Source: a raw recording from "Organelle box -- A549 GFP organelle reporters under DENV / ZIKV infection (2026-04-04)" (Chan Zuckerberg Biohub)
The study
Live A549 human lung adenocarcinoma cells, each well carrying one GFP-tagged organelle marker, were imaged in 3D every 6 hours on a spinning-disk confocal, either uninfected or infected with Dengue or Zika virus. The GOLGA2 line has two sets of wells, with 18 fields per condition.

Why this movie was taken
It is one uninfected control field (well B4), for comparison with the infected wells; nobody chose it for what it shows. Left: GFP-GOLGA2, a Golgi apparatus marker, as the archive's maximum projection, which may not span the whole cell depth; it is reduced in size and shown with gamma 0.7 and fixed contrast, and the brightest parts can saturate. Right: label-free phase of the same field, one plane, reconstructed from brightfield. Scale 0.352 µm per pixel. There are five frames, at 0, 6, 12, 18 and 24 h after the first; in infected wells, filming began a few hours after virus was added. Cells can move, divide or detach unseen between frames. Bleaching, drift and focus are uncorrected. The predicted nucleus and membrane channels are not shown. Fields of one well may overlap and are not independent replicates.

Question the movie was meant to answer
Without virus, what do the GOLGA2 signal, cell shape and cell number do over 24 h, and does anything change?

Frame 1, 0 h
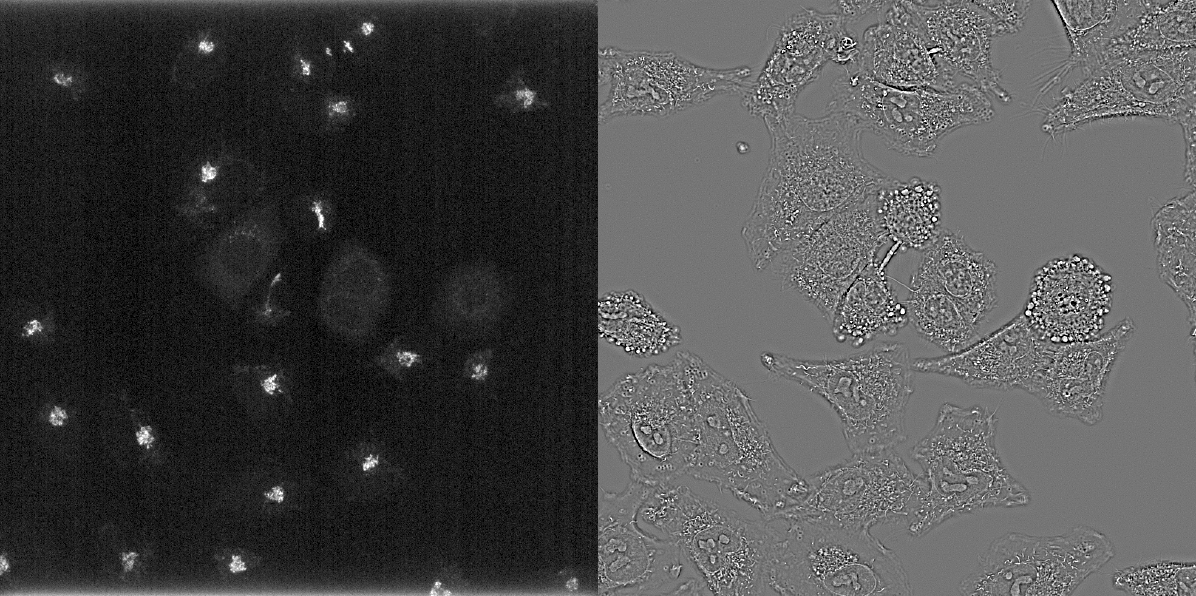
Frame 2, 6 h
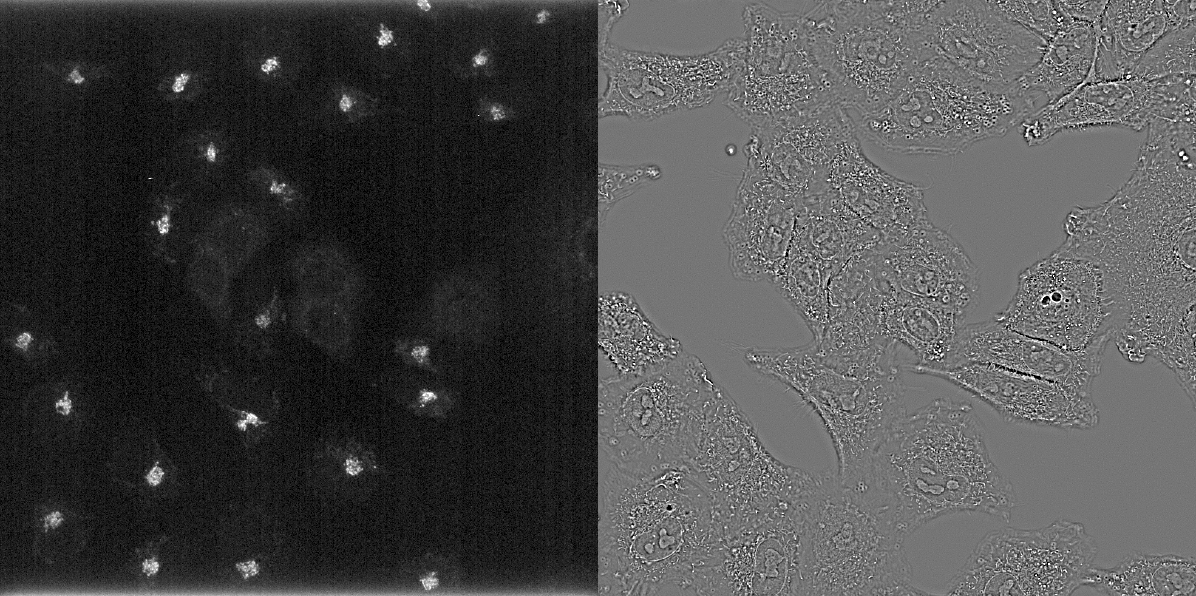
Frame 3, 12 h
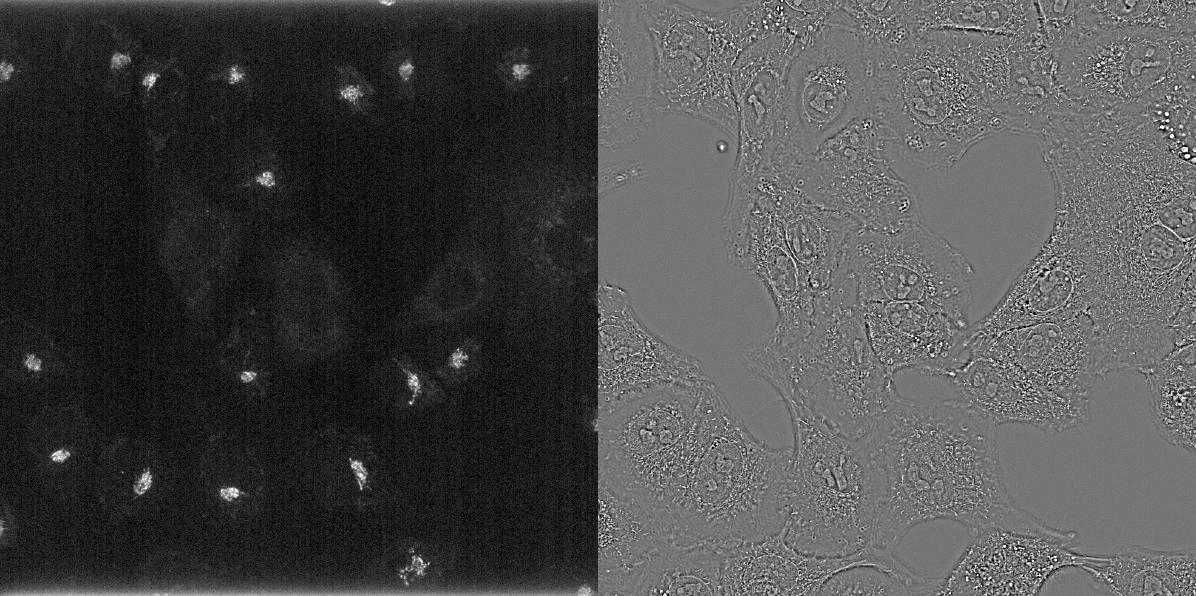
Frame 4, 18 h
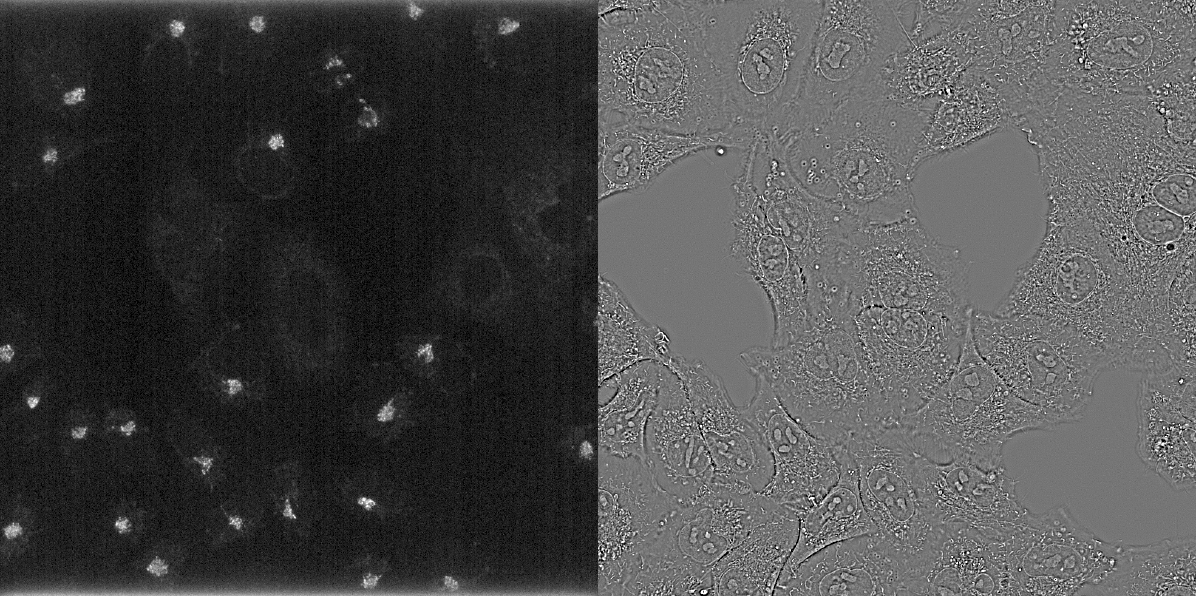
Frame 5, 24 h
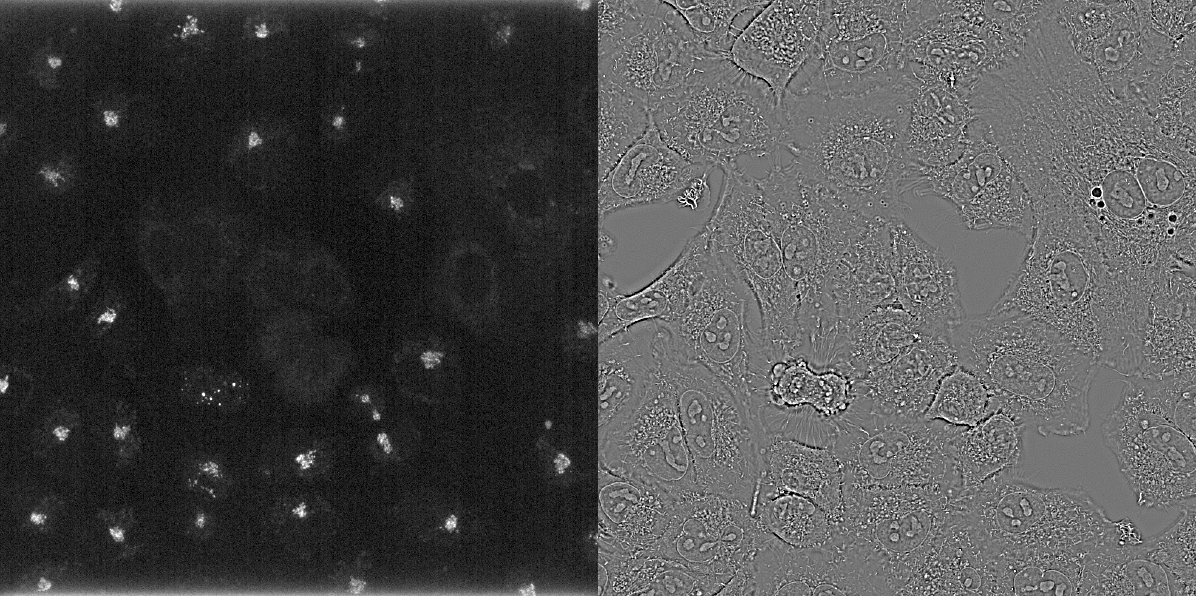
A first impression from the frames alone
The diffuse-GOLGA2 state persists through apparent divisions and looks inherited. Seen: these cells show haze that dips over the nuclei, with no compact cluster, in all five frames. The left patch goes from one nucleus to two by 6 h, and the central patch from two to about four by 24 h, without a ribbon appearing. Known: an interphase Golgi normally re-forms soon after mitosis, so 6 h gaps should show it. Inference: a stable low-expression, mistargeted-tag or autofluorescent lineage is more likely than lasting Golgi breakdown. In infected wells such cells could be scored wrongly as having Golgi loss. The two patches lie close together, so they may be one clone, but this field cannot show that.

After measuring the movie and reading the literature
Cells without a labelled Golgi stay so
In one uninfected culture, three cells with only a faint haze of the Golgi label became six, as if by division, and none of the six showed the usual bright Golgi spot; a weakly or wrongly labelled sub-population fits best, but the Golgi itself was not tested.

The tests that would settle this (a second Golgi marker, endogenous GM130, untagged cells, genotype, dense time-lapse) are not in this dataset. What follows is a description with an inferred cause.

Most cells of this GFP-GOLGA2 line show one compact juxtanuclear Golgi. In this uninfected field the left and central cells carry faint haze instead in all five frames. Peaks at their nuclei are 12-28 units, against a minimum of 67 for ribbon cells. Three diffuse nuclei at 0 h become six by 24 h, through one inferred division on the left and two in the centre. None of the six has a ribbon. Only the two left daughters were followed, for four frames; the four central ones were seen once. Other nearby diffuse cells stay accounted for, which makes immigration less likely, but no division was filmed. One ribbon cell dividing in uninfected_3 shows that compact clusters can be back within 6 h.

Several measurements cut against a simple stable diffuse state. The left cell has a puncta arc at 0 h. The central nuclei show no dip at 0 h. Haze fades from about twice to about equal the level round other cells' ribbons. In uninfected_3 one spread, non-dividing cell goes from bright fragmented puncta to faint ones over 24 h, so a dim state can be acquired; in uninfected2_6 one faint cell may have gained a ribbon, or a neighbour's ribbon lies beside it.

Ribbon-poor cells are present at the first frame of all five other movies, faintly in one, so virus is not needed. No second division of a diffuse cell could be tracked, so inheritance rests on this field.

A weakly tagged, mistargeted or untagged sub-population remains the best explanation, at about 60%. Shape-matched cells at 0 h favour some non-Golgi GFP; equality at 24 h leaves autofluorescence open. Lasting dispersal of the Golgi or GOLGA2 is about 20%. Growth does not rule it out, since GM130-knockout RPE-1 cells proliferate. The maximum projection may not span the cell and could hide a ribbon, but sharp neighbours and persistence as cells flatten make this unlikely. Single-plane phase could hide a nucleus, and 6 h sampling hides the divisions.

The record does not describe how the line was made, and no paper was found. Uneven labelling of tagged populations is known (PMC11037917); what is new is only this example. In practice, cells without a GFP ribbon should be counted at time zero before Golgi loss is scored in infected wells.

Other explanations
1. Lasting dispersal of the Golgi or of GOLGA2: about 20%. For: puncta arc; the uninfected_3 cell losing bright puncta without virus; intermediate perinuclear patterns in uninfected_3, uninfected_1 and DENV2_3. Against: 6 of 6 final nuclei lack even puncta as bright as that cell at 0 h, haze is near background, and the cells apparently divide. Division does not refute it: GM130-knockout RPE-1 cells proliferate, with only a mildly fragmented Golgi (PMC6464164).
2. Pure autofluorescence of GFP-negative cells: a sub-type of the best explanation, about a third of its 60%. For: equality at 24 h; against: matched cells at 0 h.
3. Ribbon outside the projected depth, or focus: about 8%. The projection may not span the cell; but neighbours are sharp and the state lasts as the cells flatten.
4. Extra nuclei are immigrant or previously hidden: about 10% (this concerns inheritance, not the label); 6 h gaps leave it open.
5. Mitotic or early-G1 dispersal: under 3% for the left pair (four frames in interphase). It cannot be excluded for the four central nuclei at 24 h taken alone, though their mothers lacked ribbons for 18 h.
6. Bleaching, saturation, display: under 2% as cause; 7-117 saturated pixels per frame, ribbon sums fall about 19%. Bleaching may contribute to the fading haze.

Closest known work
Nearest opened: PMC11037917 (passages), split-mNeonGreen tagging, which says random lentiviral integration of the large fragment gives a heterogeneous population with inconsistent expression and silencing. Same: uneven labelling of tagged lines. Differs: iPSCs; no Golgi and no diffuse lineage followed; this archive's tag design is unknown.
PMC6464164 (passages): GM130-knockout RPE-1 clones have a mildly fragmented, mostly organised Golgi and proliferate. Differs: engineered knockout and antibody staining.
PMC5356442 (passages): heritable clonal phenotypes in a cancer cell population. Differs: epithelial/mesenchymal ratio, not a label.
Not opened, abstracts only: PMC6972958, GM130 degradation and Golgi dispersal under stress; PMC7160038, droplets of overexpressed GM130.
Left as new: only the example, three diffuse GFP-GOLGA2 nuclei becoming six without a ribbon in an uninfected control of this archive.

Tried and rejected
Haze-threshold segmentation merged diffuse patches with ribbon neighbours (left at 0 and 6 h, and others); replaced by manual ellipses and discs. Automatic haze regions over all movies mixed ribbon halos and edge bands with diffuse cells and its output was cut off before DENV2_3, so no fraction of cells is given. The 0 h left-patch sum is contaminated by neighbours and unused. A ZIKV2_3 diffuse cell gains brighter puncta by 24 h, and bright puncta appear at a DENV2_3 diffuse site at 18 h beside a rounded refractile cell; cell identity and any role of virus could not be settled. Common clonal origin of the two patches could not be tested. Four listed movies stayed unopened (limit of five).

